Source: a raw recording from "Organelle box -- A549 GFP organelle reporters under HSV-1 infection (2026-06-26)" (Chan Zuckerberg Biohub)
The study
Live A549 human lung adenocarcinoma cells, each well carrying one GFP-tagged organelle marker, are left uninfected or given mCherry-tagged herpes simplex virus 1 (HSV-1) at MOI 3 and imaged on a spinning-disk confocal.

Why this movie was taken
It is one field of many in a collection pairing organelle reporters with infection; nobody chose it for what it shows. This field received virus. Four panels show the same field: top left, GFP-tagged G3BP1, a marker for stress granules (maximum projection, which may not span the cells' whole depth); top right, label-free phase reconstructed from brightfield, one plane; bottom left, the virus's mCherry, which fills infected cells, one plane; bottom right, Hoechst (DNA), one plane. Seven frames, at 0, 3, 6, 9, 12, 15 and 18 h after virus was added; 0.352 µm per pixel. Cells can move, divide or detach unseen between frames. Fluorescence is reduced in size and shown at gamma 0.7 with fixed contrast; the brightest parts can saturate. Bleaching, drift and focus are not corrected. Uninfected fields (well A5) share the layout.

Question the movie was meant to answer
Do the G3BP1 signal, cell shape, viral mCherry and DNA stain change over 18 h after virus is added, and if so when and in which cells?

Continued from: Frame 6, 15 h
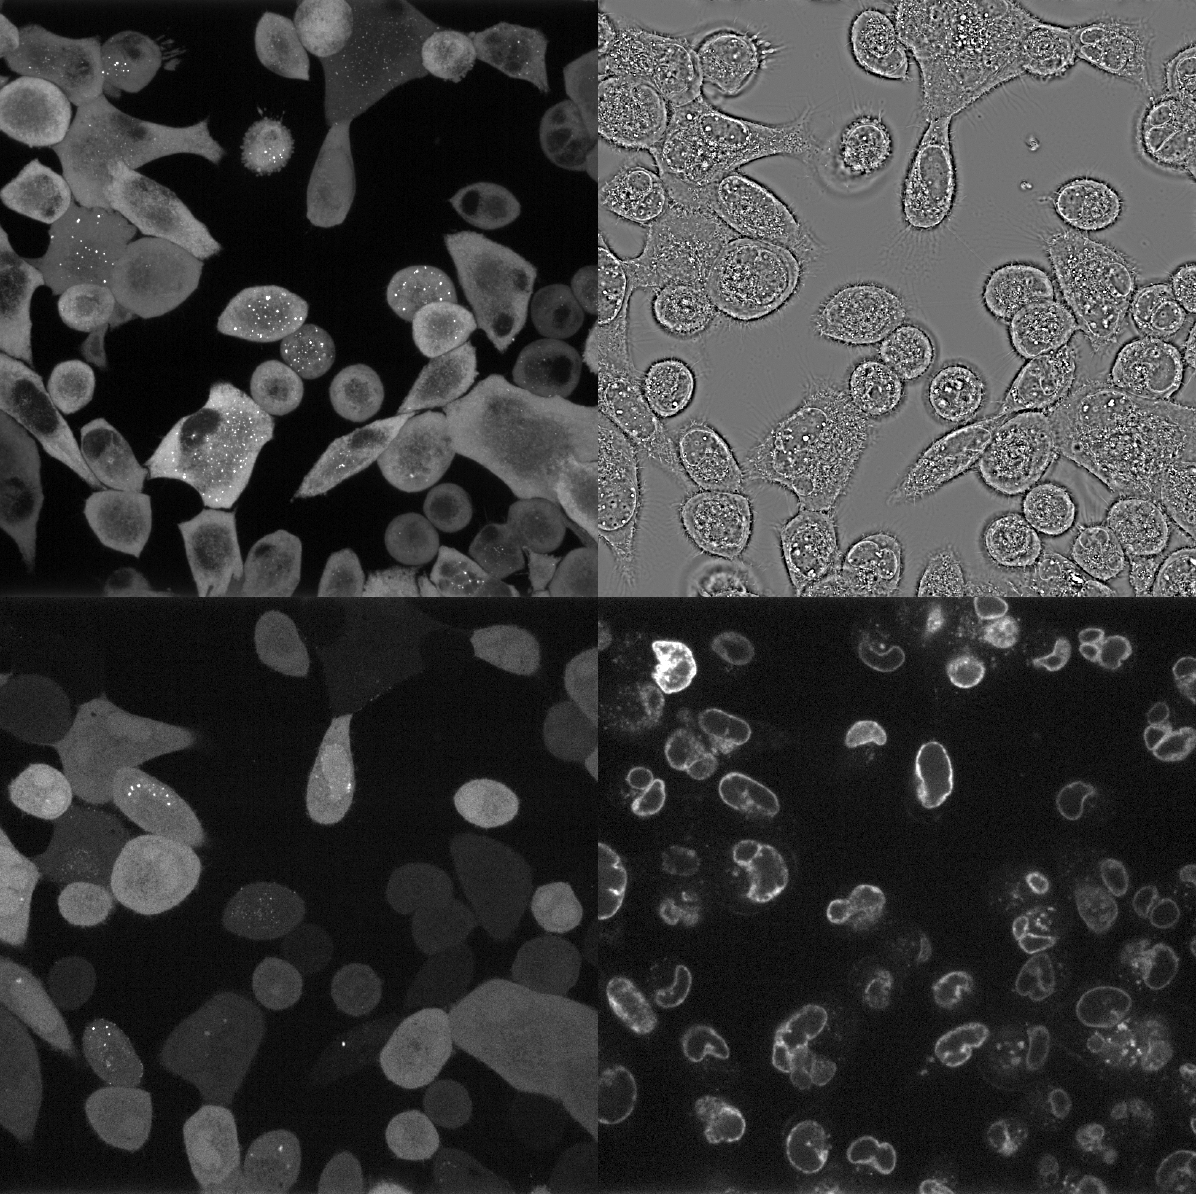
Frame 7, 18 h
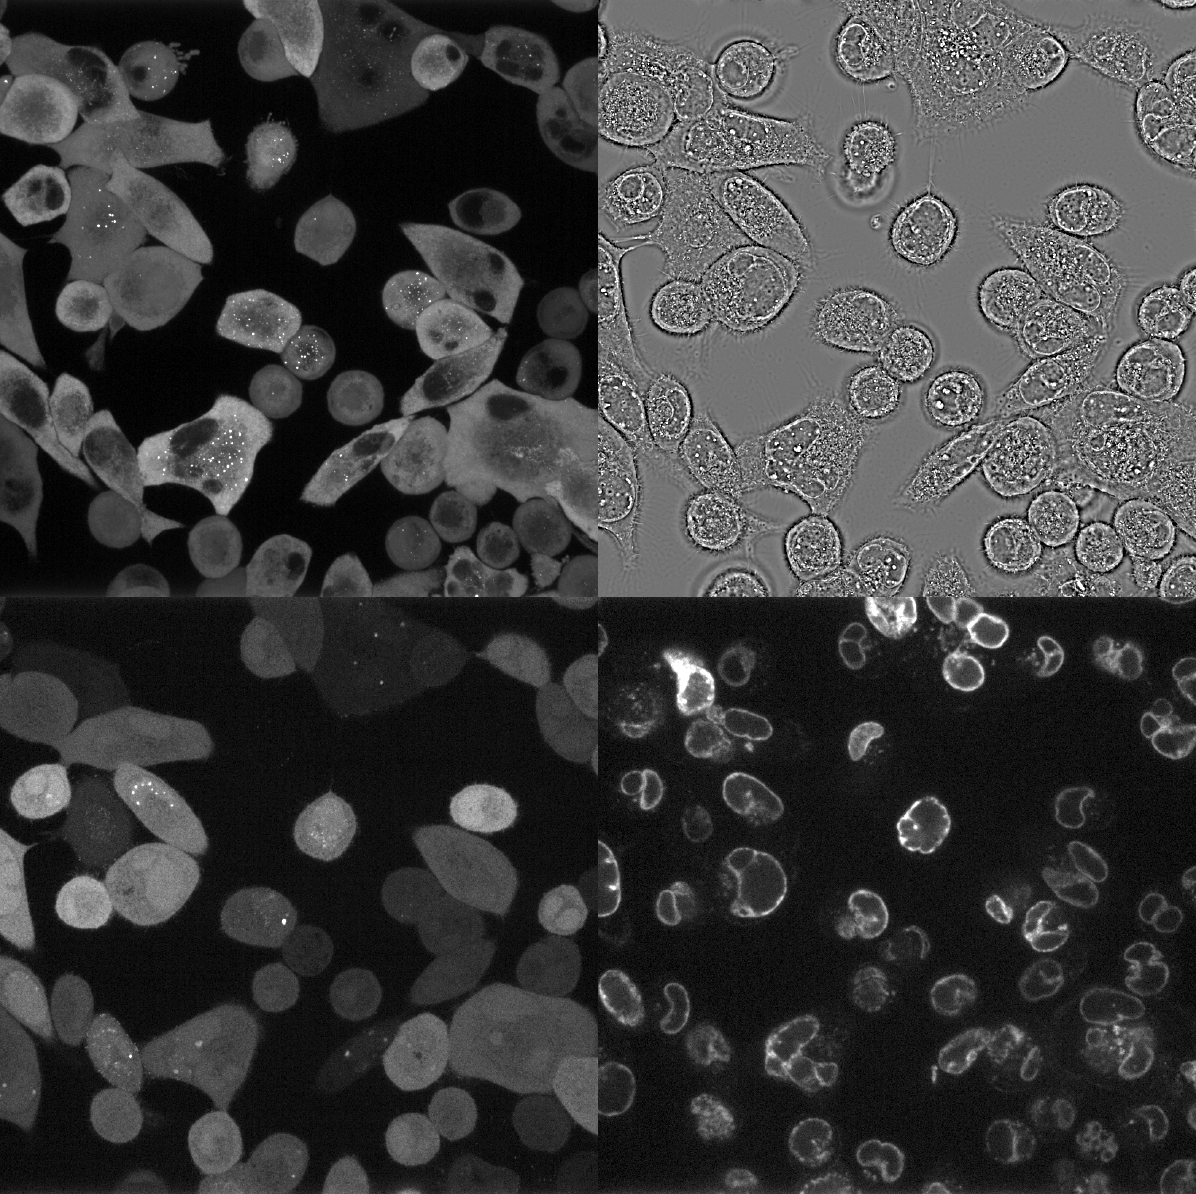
Infection now reaches most cells, with mCherry over about nine tenths of the cell area, but G3BP1 condensation does not follow one fixed sequence. The multinucleate cell roughly doubles its mCherry yet keeps prominent foci, while the polygonal cell beside the overlapping pair becomes clearly mCherry-positive with essentially smooth G3BP1 at 15 and 18 h. A brief response between frames could be missed. Antagonists such as ICP34.5 and Us11 probably win in some cells and not in others.

In the dim flat cell at left, scattered foci give way to fewer, slightly larger ones, many clustered near the nucleus, while their combined signal changes little. Granule fusion would explain this if translation stays stalled. The large top cell, still faint in mCherry, instead has fewer foci.

The teardrop cell has rounded up, leaving a thread toward its former neighbour, so loss of adhesion continues. Its mCherry remains bright and its DNA stays at the nuclear rim. The angular cell's nucleus is also still hollow, consistent with persistent replication compartments. In the elongated cell beside it, bright mCherry puncta lie inside the DNA rim, so the reporter collects at discrete nuclear sites. Most rounded cells retain cytosolic signal, so widespread lysis is not evident by 18 h.

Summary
G3BP1 is normally dispersed in the cytosol and condenses into stress granules when stalled translation releases mRNA from ribosomes. HSV-1 can provoke that stall through PKR and, in other work, counters it with ICP34.5, Us11 and vhs (PMC6821131). At 0 h G3BP1 was smooth and the cells were spread. By 3 h a few cells had foci and many had contracted, before any mCherry was detectable. mCherry appeared faintly in a few cells at 6 h and covered about 33%, 59%, 85% and 90% of the cell area at 9, 12, 15 and 18 h. From 6 h many nuclei showed DNA pushed to the rim, some before clear mCherry, probably by viral replication compartments. Two neighbouring cells apparently fused between 3 and 6 h. Foci first favoured cells without clear mCherry, then from 12 h also appeared in positive cells, while the brightest stayed mostly smooth. Some cells kept their foci and others apparently lost them. Rounding continued to 18 h without evident widespread lysis, so the balance between stress response and viral suppression seems to differ from cell to cell.

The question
Partly answered: all four readouts change. Cell shape changes by 3 h, before any cell is mCherry-positive, and rounding is widespread by 9 h. mCherry begins in a few cells at 6 h and spreads through 18 h. Nuclear DNA forms rims from 6 h, most strikingly in mCherry-positive cells at 9–18 h. G3BP1 foci arise in a minority from 3 h; the 9 h frame best shows their separation from mCherry, and 15–18 h show the exceptions. The brightest G3BP1 levels roughly halve over 18 h, starting before mCherry appears, though rounding and projection depth contribute. Two uninfected fields stayed spread, divided, kept their G3BP1 level and showed no DNA rims, no mCherry and only lone perinuclear specks. That ties the changes to the infected wells, not to imaging. It does not show which mCherry-negative cells were infected, or exclude stress from the inoculum itself. Another infected well (B5) had not opened gaps by 3 h, so the timing of contraction varies. Three-hour gaps limit tracking.

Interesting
1. Foci are commonest at low or intermediate mCherry and several times sparser in the brightest cells, and the dim flat cell's foci become fewer and slightly larger by 18 h. Infection may stall in cells whose stress response wins. The pattern is moderately certain in this field, its cause uncertain. Test by faster imaging with phospho-eIF2α staining, PKR-knockout cells and ICP34.5-deficient virus.

2. The large multinucleate cells at the top and below centre become mCherry-positive late, although their larger surface might be expected to capture more virus. Dilution in a large cytoplasm or slower viral expression could explain this; the lower one already had DNA rims at 12 h, when its mCherry was barely detectable. With two cells, confidence is low. Test by relating onset and integrated mCherry to cell volume and nuclear number.

3. Bright mCherry puncta appear in some cells from 9 h. In the teardrop cell at 12 h and the elongated one beside the angular cell at 15 and 18 h, most lie inside the DNA rim, so they are nuclear. Their place is fairly certain in these cells; their identity is not. Test with markers of replication compartments (ICP8), capsids and nuclear bodies, or by electron microscopy of the same cells.

